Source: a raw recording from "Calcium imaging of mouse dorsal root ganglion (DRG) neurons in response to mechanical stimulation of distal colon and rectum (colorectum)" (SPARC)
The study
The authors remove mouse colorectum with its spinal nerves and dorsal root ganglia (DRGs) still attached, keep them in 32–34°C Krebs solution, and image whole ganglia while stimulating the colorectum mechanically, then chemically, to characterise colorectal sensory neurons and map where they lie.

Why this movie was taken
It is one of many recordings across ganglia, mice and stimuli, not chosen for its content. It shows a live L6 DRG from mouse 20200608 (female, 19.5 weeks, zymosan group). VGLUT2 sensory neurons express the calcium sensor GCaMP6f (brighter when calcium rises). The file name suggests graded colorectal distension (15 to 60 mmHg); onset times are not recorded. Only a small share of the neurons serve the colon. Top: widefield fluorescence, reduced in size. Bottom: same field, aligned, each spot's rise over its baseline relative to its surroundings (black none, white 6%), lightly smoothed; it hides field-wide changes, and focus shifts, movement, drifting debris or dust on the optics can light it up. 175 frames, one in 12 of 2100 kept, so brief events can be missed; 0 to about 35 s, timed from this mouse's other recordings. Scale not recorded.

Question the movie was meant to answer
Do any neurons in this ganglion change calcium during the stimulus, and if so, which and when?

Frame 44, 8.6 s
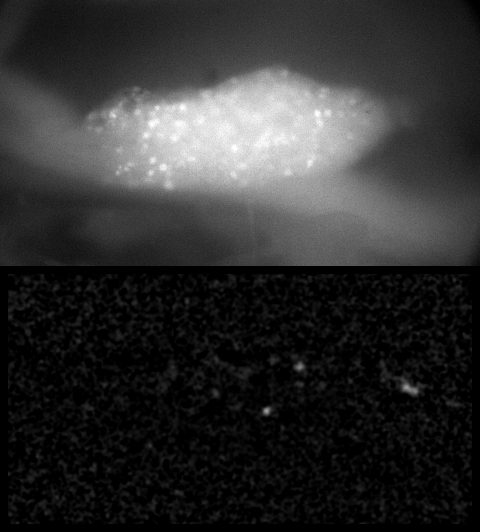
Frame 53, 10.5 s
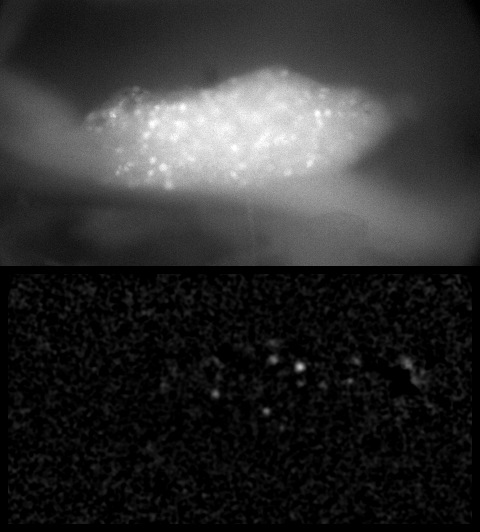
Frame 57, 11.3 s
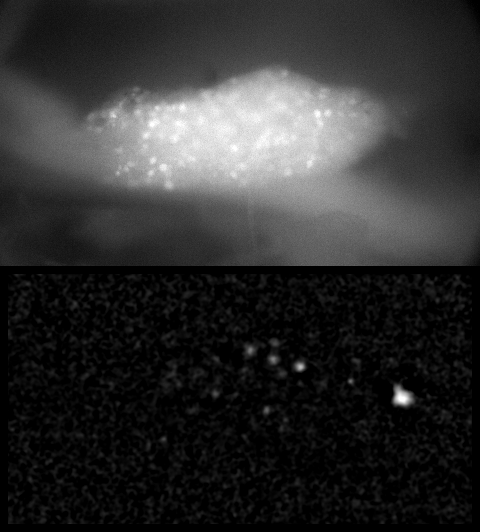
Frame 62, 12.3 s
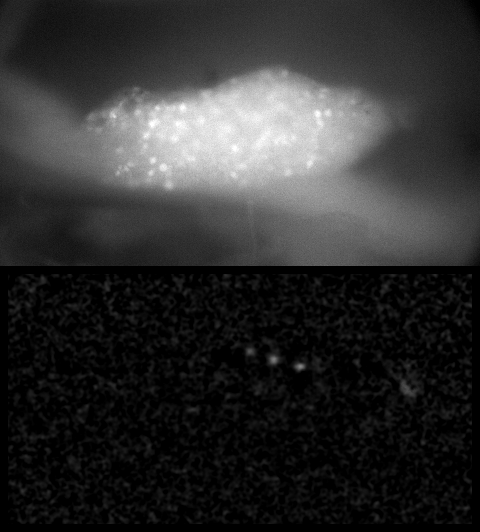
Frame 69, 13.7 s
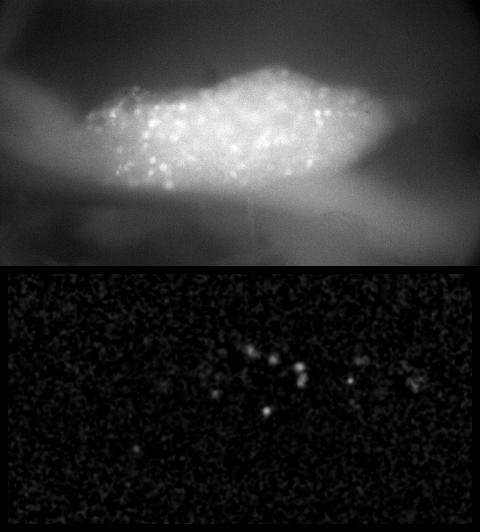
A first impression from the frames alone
Response gain changes in opposite directions: early responders drop out as others grow. Frames: the strongest first-wave cell loses its signal during wave 2 and stays near background as wave 3 starts. The first responder is strong in waves 1 and 2 and weaker in waves 3 and 4. The outermost margin soma grows from wave 2 to wave 4. Inference: if pressure rose at each step, graded afferents should not fall silent at higher pressure. The loss could reflect adaptation, spike failure on the way to the soma, depolarisation block or a phasic low-threshold class. The gains fit higher threshold or sensitisation. The population may encode intensity partly by turnover rather than simple addition.

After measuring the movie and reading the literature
A few gut neurons fade while most grow
During four successive waves of activity, probably rising stretch of a mouse colon, 3 of 17 responding sensory neurons ended weaker than they began and 14 ended stronger, but neither of the two fading neurons that could be checked faded in a second run, so this is not shown to be a fixed code for pressure.

What would decide this is missing: logged pressures, randomised or constant steps, matched focus and several repeats. With one usable repeat, the cause is untested.

Sensory neurons of the colon are expected to fire more as the gut is stretched harder. The first reader saw neurons in one L6 ganglion change in opposite directions across four waves and suggested that pressure is encoded partly by exchanging cells.

Opposite changes are there, but lopsided. After re-registering the raw fluorescence and fitting overlapping cells jointly, 3 of 17 responding spots end weaker than they began and 14 end stronger. The margin neuron rises from nothing to 4.9, 13.9 and 17.7%; the first responder falls from 9.0% in wave 2 to 4.9% in wave 4. Static bright cells, focus and overall brightness hardly change in this run.

The claimed silence of the strongest early neuron is overstated. It roughly halves and fires again to about 9% near 28.5 s. It looks dark in the processed panel partly because brightening neighbours are subtracted as background, though spill from them also makes its late size uncertain. A third fading cell, l215, has motion artefacts beside it.

A second distension run in the same ganglion argues against a fixed exchange. Neither of the two fading cells that respond there fades again (0 of 2); the third is silent. The margin neuron and f303 are already strong at the first wave and decline slightly. Eleven shared cells show no positive correlation of slope between runs (rho -0.35, p 0.30), too few to prove independence. The first active wave shifts in 6 of 11, by a large response in 4, and is unchanged in 5.

Some evidence favours ordinary thresholds: 6 of 9 shared growing cells keep a positive slope, 3 beyond noise, and one starts at wave 3 in both runs. More cells shift earlier than later, as unequal pressure would give. Lower contrast in run 2 (1.57 against 2.16) leaves a focus difference open.

I infer ordinary adaptation plus a changing state of endings or gut wall, at about 55%. The source paper gives rising 5-s steps and classes neurons by the steps they answer, but warns that GCaMP6f size does not measure firing reliably. Decline over repeated distension is typical (PMC4220011), and opposite gains and losses occur in skin afferents after inflammatory mediators (PMC5117853).

What is left as new is narrow: large shifts in 4 of 11 neurons between two runs, in one ganglion of one mouse.

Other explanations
1. Fixed pressure code by turnover (first reader): about 7%. For: 3 of 17 cells fall in the main run. Against: 0 of 2 testable ones fall again; 14 of 17 rise.
2. Stable higher thresholds explain growth: real for some cells, about 15% as a general account. For: m174 starts at wave 3 in both runs; c250, m174, t283 grow in both. Against: margin and f303, absent or near-absent in wave 1 of the main run, are strong in wave 1 of run 2.
3. Different effective pressure, step order or gut-wall state between runs: about 30% as the main cause of the mismatch. For: no pressure log; 4 cells earlier against 2 later. Against, weakly: m174 keeps its wave-3 onset, but that is one cell and its amplitude is about half in run 2; two cells shift later.
4. Background subtraction, overlap, focus or motion: largely explains the claimed silence of e300, possibly l215's wave-4 loss and e300's absence in run 2. The shear movie 3s_S, where e300 is also silent, does not settle this because the stimulus differs. It does not explain margin (large signal, centroid within about 0.5 px when active).
5. Depolarisation block or spike failure before the soma: below 5%, untestable with calcium alone; e300 firing again in wave 4 argues against a lasting block.
6. Indicator non-linearity: the paper warns that GCaMP6f magnitude is not a reliable measure of firing, so 'gain' cannot be read quantitatively. Responded or not is safer.
The rivals overlap, so the figures are rough and need not sum to 100%.

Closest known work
Nearest for fading: PMC4220011 (passages opened). Mouse colonic nerve; second and third phasic distensions at constant 80 mmHg give smaller peaks, stabilising by the fourth to sixth; desensitisation is called typical. Same: decline over successive distensions. Differs: whole nerve, constant pressure, about 9 min apart, no individual cells growing in parallel.
Nearest for opposite changes: PMC5117853 (passages opened). GCaMP3 in L6 DRG skin afferents; after inflammatory soup 22% of 45 cells increased and 27% decreased, some losing response. Same: opposite changes among cells of one ganglion level. Differs: skin, applied mediators, significantly fewer changes in vehicle controls.
PMC6513768 (opened): same lab and stimulus, low- and high-threshold classes; notes calcium magnitude varies between neurons. No drop-out or cross-run comparison in passages read.
PMC3791392 (keyword passages): low-threshold wide-range rectal afferents fire more into the noxious range, unlike e300.
PMC4686302 (abstract opening only, a check, not opened): T-junction spike propagation model.
Left as new, if pressures matched: large shifts of first active wave in 4 of 11 shared colorectal neurons between two runs in one ganglion.

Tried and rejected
- Processed panel as a measure of e300: rejected; neighbours are in its background. Excerpting: one frame in 12 still samples each 5-s wave about 25 times, so the slow changes are not aliasing, though brief events can be missed. Widefield overlap and size reduction can mix e300, f303 and g301.
- Bleaching, whole-field focus loss, repeats, saturation: checked, not the cause within the main run.
- S1 20200901 and L6 20200630 as replicates: not testable (no convincing somata; motion and dust rings).
- Run 2 g301 and d273 as quantitative: rejected. g301's fit slides toward f303; d273 has a negative artefact in wave 4.
- Position checks that went against me: in run 2 'deep' moves up to about 2 px and broadens in waves 3-4; f303's fit fails in main wave 1 and is pulled toward g301 in wave 2; l215 broadens in run 2 waves 3-4.
- Ganglion mean in run 2 is -0.7 to +0.3% against +0.7 to +1.0% in the main run, so the runs differ in overall brightness course.
- e300 in shear 2s_S: fit width 6 px, not relied on. Shear movies were not used as pressure tests.
- Spot list was picked by eye from the movies, and the 2% and 2.5% cut-offs were not pre-set. Counts change with cut-off.
- Searches for run-to-run instability of visceral afferents found no direct match; limited.

